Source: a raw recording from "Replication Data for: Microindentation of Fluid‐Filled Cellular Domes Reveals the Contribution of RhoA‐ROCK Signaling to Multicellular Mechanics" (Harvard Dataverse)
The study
The authors work with cell monolayers that form fluid-filled domes, places where the sheet lifts off the dish, and indent them with a micro-tensiometer to test the role of RhoA-ROCK signalling in multicellular mechanics. The cell type is not stated; a lab sheet suggests iPSC-derived choroid-plexus-like epithelium.

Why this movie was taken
It belongs to a permeability assay with 4 kDa dextran. The same nine fields were recorded twice at '0hr' and twice at '2hr' of Rho activation (probably Rho Activator II, dose unknown), with no untreated time-matched control. This is field 1, last of four recordings, begun 183 min after the first baseline began, with higher detector gain. Top view, live. Grey is 488 nm-excited fluorescence, inferred to be dextran; darker areas would then hold less dye in the optical section. Cells are not labelled, domes are not annotated, and the bright specks are unidentified and clipped. One confocal plane, 4x, field 3.1 mm wide, 15 frames about 86 s apart over 20 min. Times of dextran and drug addition are not recorded; no stimulus is recorded during the movie. Contrast is fixed within this movie, so brightness cannot be compared with others.

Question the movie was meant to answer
At nominally 2 h of Rho activation, does the dextran signal in and around the dome-forming monolayer change over 20 min, and if so where?

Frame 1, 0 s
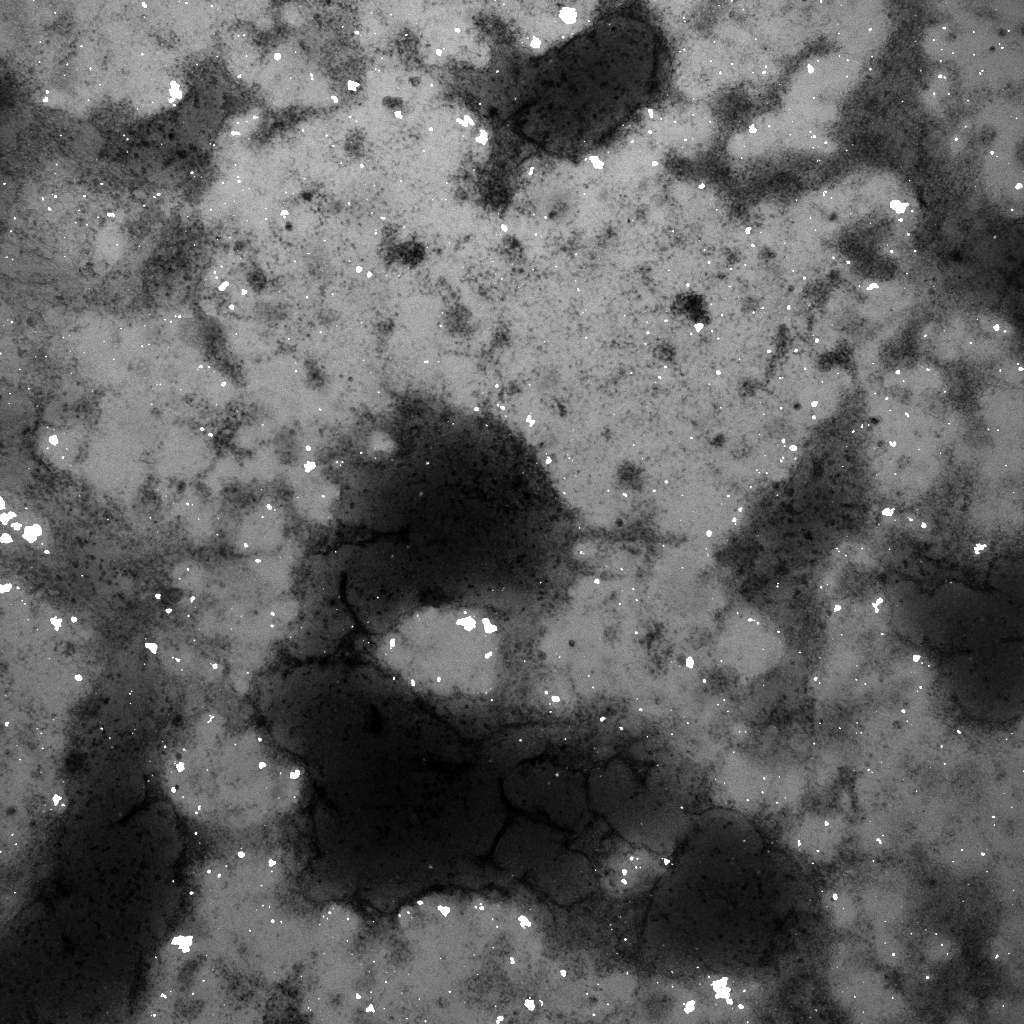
This is an epithelial sheet, possibly choroid-plexus-like, that holds fluid beneath itself. In other dome-forming epithelia, cells pump ions toward their basal side, water follows, and tight junctions slow its return, so pressure lifts weakly attached patches off the dish. Cortical actomyosin carries the resulting tension. RhoA, acting through ROCK, raises myosin contractility, which could stiffen a dome but could also pull on junctions and open the path between cells. Dextran of 4 kDa tests that path, because it should enter a sealed compartment slowly and a leaky one faster.

Nominally two hours into Rho activation, the dye is still unevenly distributed. Dextran probably fills the broad bright areas, while several rounded or lobed regions, roughly 0.4 to over 1 mm across, hold much less of it in this plane. These are plausibly dome lumens that still exclude dye, although thick tissue displacing the medium would look similar. Thin dark lines border and subdivide some of them, perhaps folds or seams where neighbouring domes meet. The dark regions are not equally dark, and some edges are graded, which could reflect partial dye entry or a sloping sheet crossing the optical section. One frame cannot separate these; filling over the next 20 min would point to leak.

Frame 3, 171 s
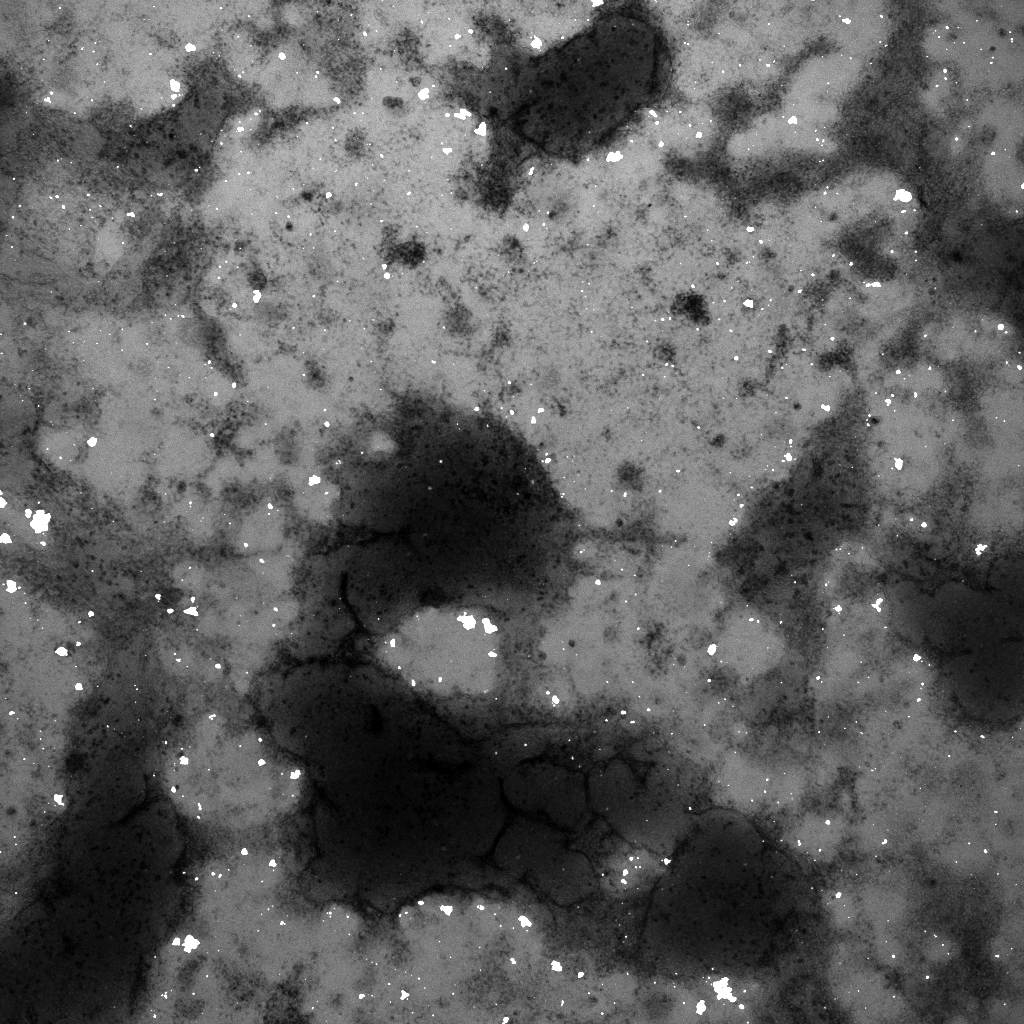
The sheet keeps its dye pattern over these three minutes, with no sign that any dome is collapsing. The dark regions and the seams between them keep their outlines, and relative to the surrounding dye their interiors brighten by about 2% at most, too little to call filling. Free 4 kDa dextran should diffuse a few hundred micrometres in this time, so the sharper edges need something to maintain them: probably an intact cell layer around a lumen, or tissue displacing the medium. Slow leak could still be too small to see.

The bright specks do move, but the sheet does not move with them. Several shift tens of micrometres, one by about 0.2 mm, and some gather into a larger clump, while others stay lodged beside the dark regions. They are therefore probably loose aggregates or debris carried by fluid above the cells. The larger ones lie mostly over dye-rich areas, which would fit particles settling in valleys between raised domes, though solid mounds would shed them too.

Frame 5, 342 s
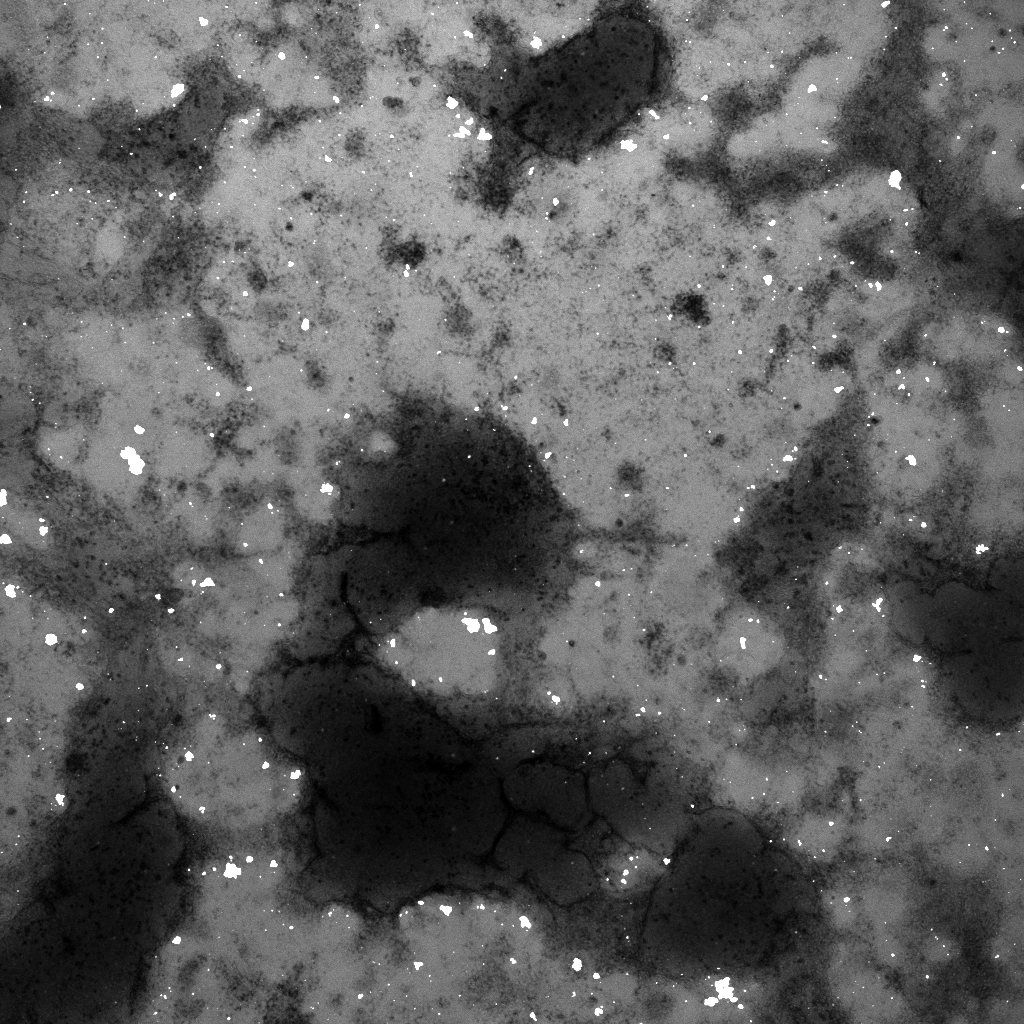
The epithelium still holds its dye pattern nearly six minutes in, so whatever keeps dextran out of the dark regions is largely stable on this timescale. No dome collapses or spreads, and the seams stay in place. Several interiors are, however, gaining on the bath: the isolated oval region and the seam-divided part of the central complex are each about 4% brighter, relative to the surrounding dye, than at the start.

The fluid around the loose aggregates is probably moving. One large clump travels about 0.3 mm and another about 0.25 mm, while those in the dye-rich pocket enclosed by dark regions barely shift. Neighbours drift different ways, so this is not the sheet or stage sliding; weak convection is a likely cause. Cilia are a weaker possibility even if this is choroid plexus epithelium, whose cilia are mostly non-motile and only transiently motile around birth [PMC4325912].

If that fluid carries the dextran too, gentle stirring should blur any unprotected dye boundary, yet the sharp ones persist. That favours a physical barrier, whether an intact cell layer over a lumen or solid tissue. The small gain could be slow leak or added haze, and cannot show whether RhoA activation altered junctions.

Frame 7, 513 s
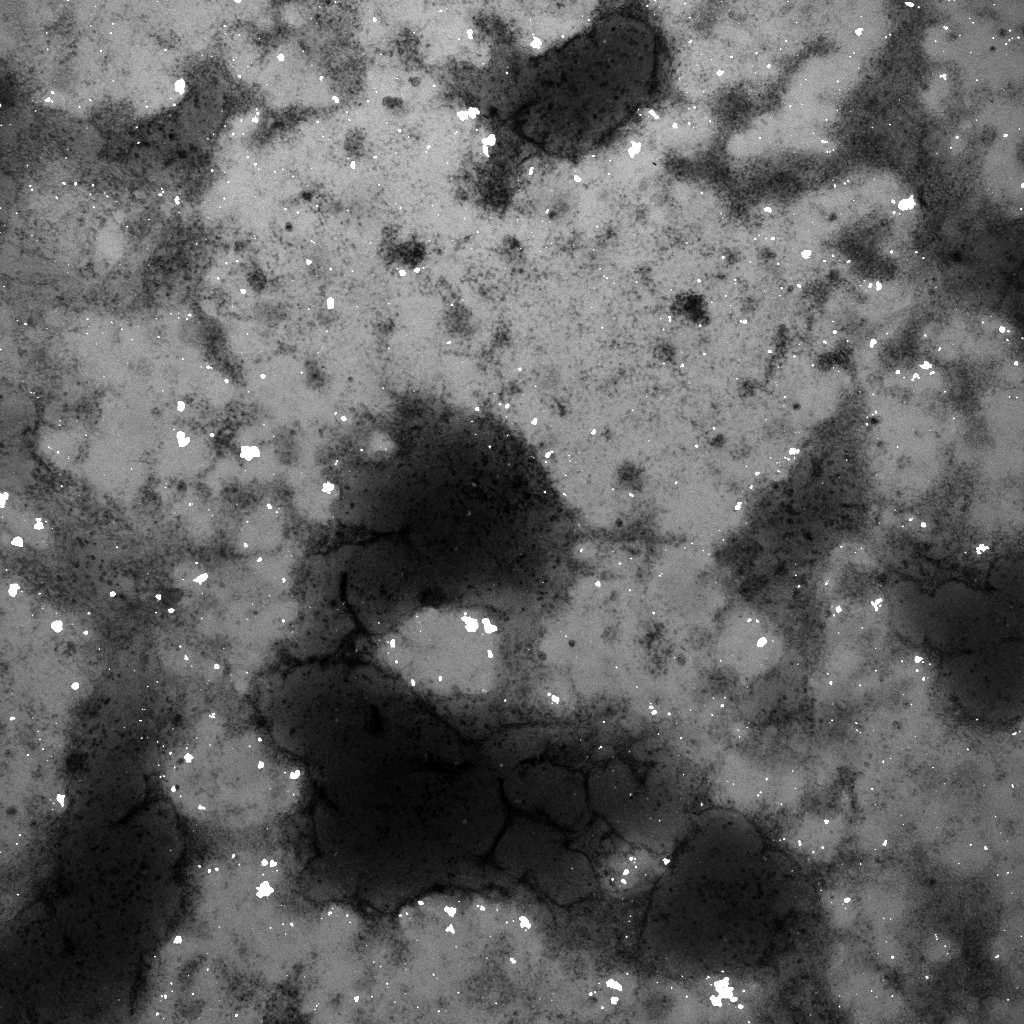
The epithelium keeps its barrier pattern through eight and a half minutes: dome-like dark regions hold their outlines and their seams stay put. Their interiors are slowly brightening relative to the bath, though, by about 7% since the start in the isolated oval region, 6% in the seam-divided one and only 2% in the upper central one. That unevenness fits slow dextran entry at rates that differ between lumens, although haze or a slight focus change could contribute. Without an untreated control it cannot be credited to the drug.

The fluid above keeps moving. A large aggregate splits: one piece travels about 0.35 mm, most of it in the first half of the interval, while its partner lags well behind. Its parts were therefore probably only loosely stuck together, as expected of debris or clumped dye rather than attached cells. Several distant aggregates share a sideways drift, which fits weak bulk flow in the medium better than unrelated motions, and makes purely local ciliary stirring less likely.

Aggregates in pockets ringed by dark regions hardly move. Raised tissue may shelter them, though sticking to the cells would also hold them.

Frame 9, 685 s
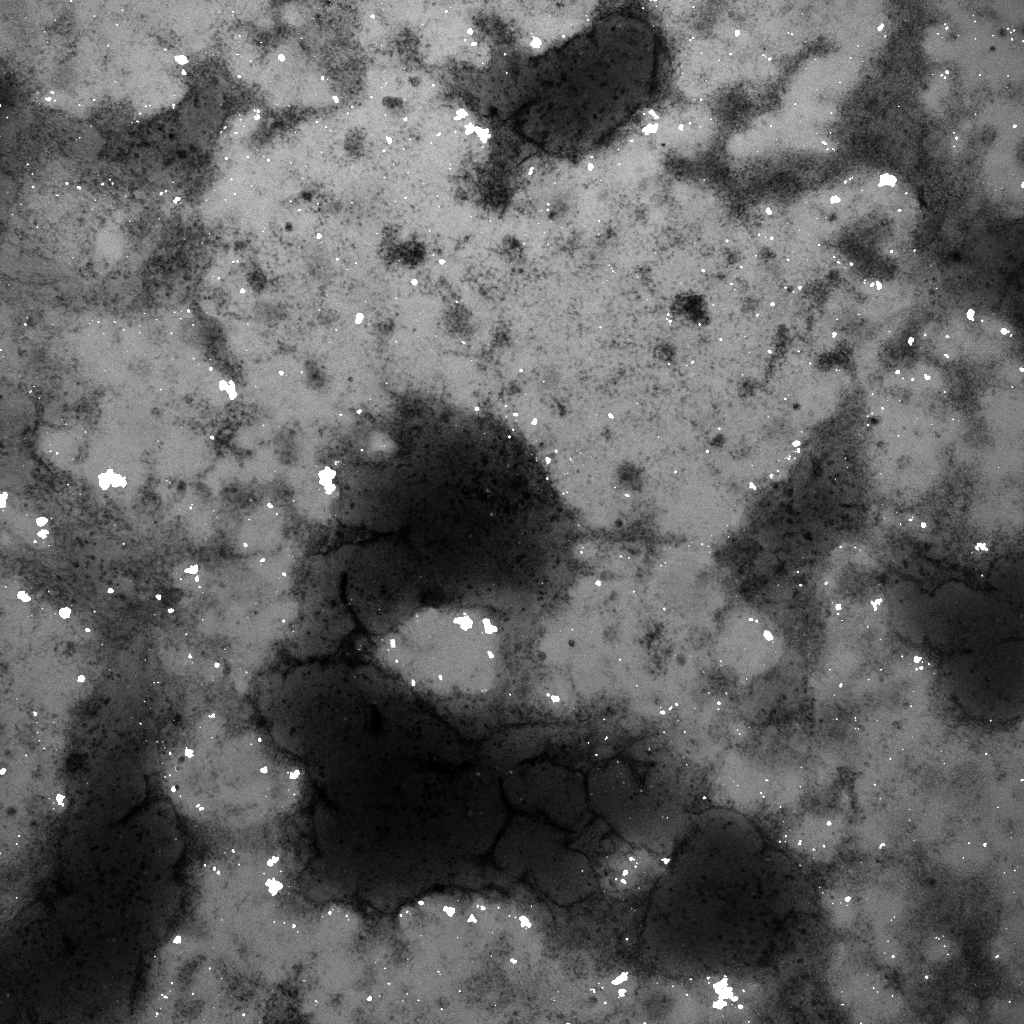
The epithelium goes on holding most dextran out of the dark, dome-like regions past eleven minutes. Their seams and sharper borders look unchanged, so this interval shows no fast leak, rupture or contraction under RhoA activation. Their interiors continue a slow rise, gaining another 1 to 2% on the bath in the oval and seam-divided regions. A barrier that had already been altered before recording could behave this way, as could an unaltered one with a normal slow leak.

Fluid above the sheet probably keeps carrying the loose aggregates. One advances toward the large central dark region and, by the end, seems to have joined an aggregate that stays lodged at its flank. That fits raised tissue trapping particles, though sticky cell surfaces or debris would catch them too. A large aggregate near one edge of the field also appears to move about 0.3 mm inward in the second half, though the 86 s spacing leaves its identity uncertain.

Aggregates on the opposite side include one moving the other way, so the shared drift I described earlier does not extend across the field; converging or circulating convection fits better.

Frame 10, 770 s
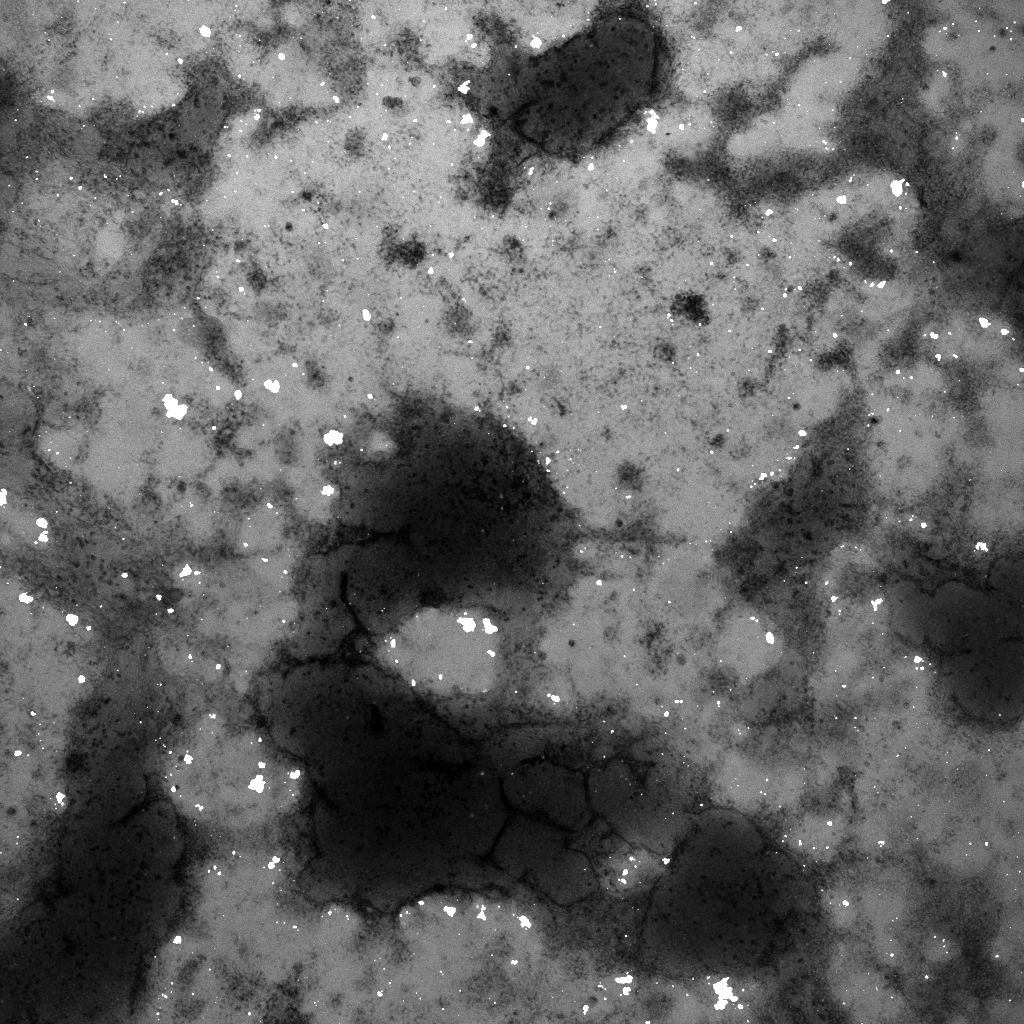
The epithelium still keeps dextran low in the dome-like regions nearly thirteen minutes in. Their seams and sharp borders look the same, with no rupture or contraction. Their interiors gain only about 1 to 2% on the bath, in line with the slow rise already under way rather than any sudden filling.

The fluid above is still moving its loose aggregates, probably at a few micrometres per second. A large clump near one side of the sheet shifts about 0.3 mm, and another apparently travels a similar distance into a rounded dye-rich pocket between dark regions. If it is the same clump, that pocket is open to the bath, so its dye need not have crossed the cells. The more fully enclosed pocket beside the central dark regions still holds its aggregates nearly in place, which fits local shelter or adhesion.

The aggregate I described as joining its neighbour at the central region's flank seems to have separated again, moving about 0.1 mm while its partner stays. That contact was therefore weak or only apparent, not lasting capture.

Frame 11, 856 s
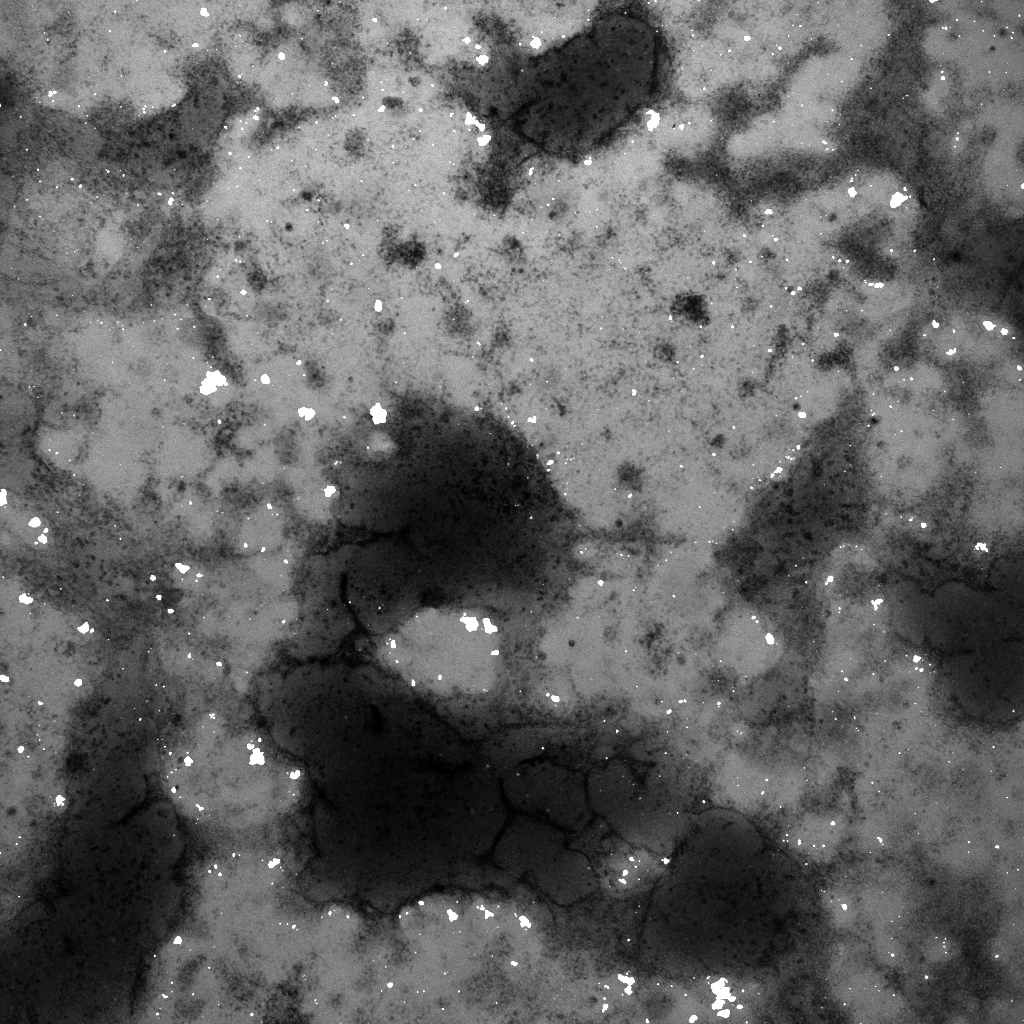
The epithelium shows no visible change in its dextran barrier over this 86 s. The dome-like regions, their seams and the small dye-rich spot at the central region's flank keep their shapes and shading, so this adds no sign of leak, rupture or contraction, though it is too short to exclude slow entry.

Fluid above the sheet is probably carrying several large aggregates together past the central dark region. Two shift about 0.14 and 0.16 mm in nearly the same direction, at just under 2 µm/s, and the faster reaches that region's graded edge. A neighbour apparently takes a different course, perhaps at another height in circulating flow, though its identity is uncertain.

A clump in the rounded pocket beside the lower dark region moves about 80 µm while smaller aggregates at the pocket's rim stay put. Flow therefore probably reaches the pocket, consistent with it being open to the bath, and local adhesion better explains the immobile neighbours than shelter alone.

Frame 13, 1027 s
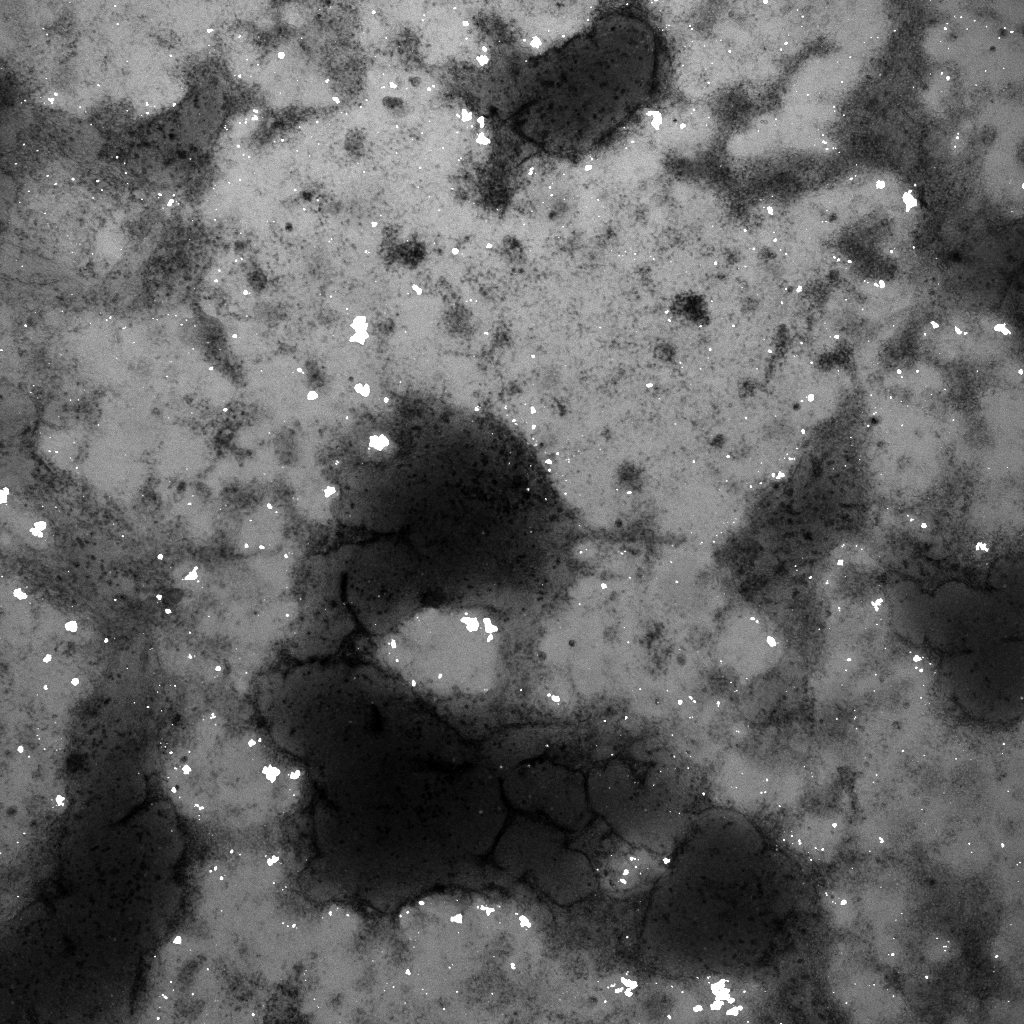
The epithelium keeps dextran low in its dome-like regions past 17 minutes. Borders and seams look the same, with no rupture or contraction, but the interiors are still slowly gaining dye signal: about 2% more relative to the bath in this interval in the oval, seam-divided and lower central regions, against less than 1% in the upper central one. Slow entry at rates that differ between regions is plausible, though added haze cannot be excluded.

One aggregate hints at the sheet's relief. It slides about 90 µm onto the small dye-rich spot at the central region's flank in the first half of the interval, then stays. That is what a particle dropping into a pit would do, so the spot is probably a bath-filled hollow rather than dye leaking through the cells, although chance sticking could look the same. The clump in the rounded pocket likewise moves about 80 µm toward the rim and stops beside a lodged neighbour.

Fluid above probably still flows unevenly. A large aggregate sits nearly still, then apparently jumps over 0.4 mm, about 5 µm/s if it is the same one, while smaller neighbours drift at roughly 1 µm/s.

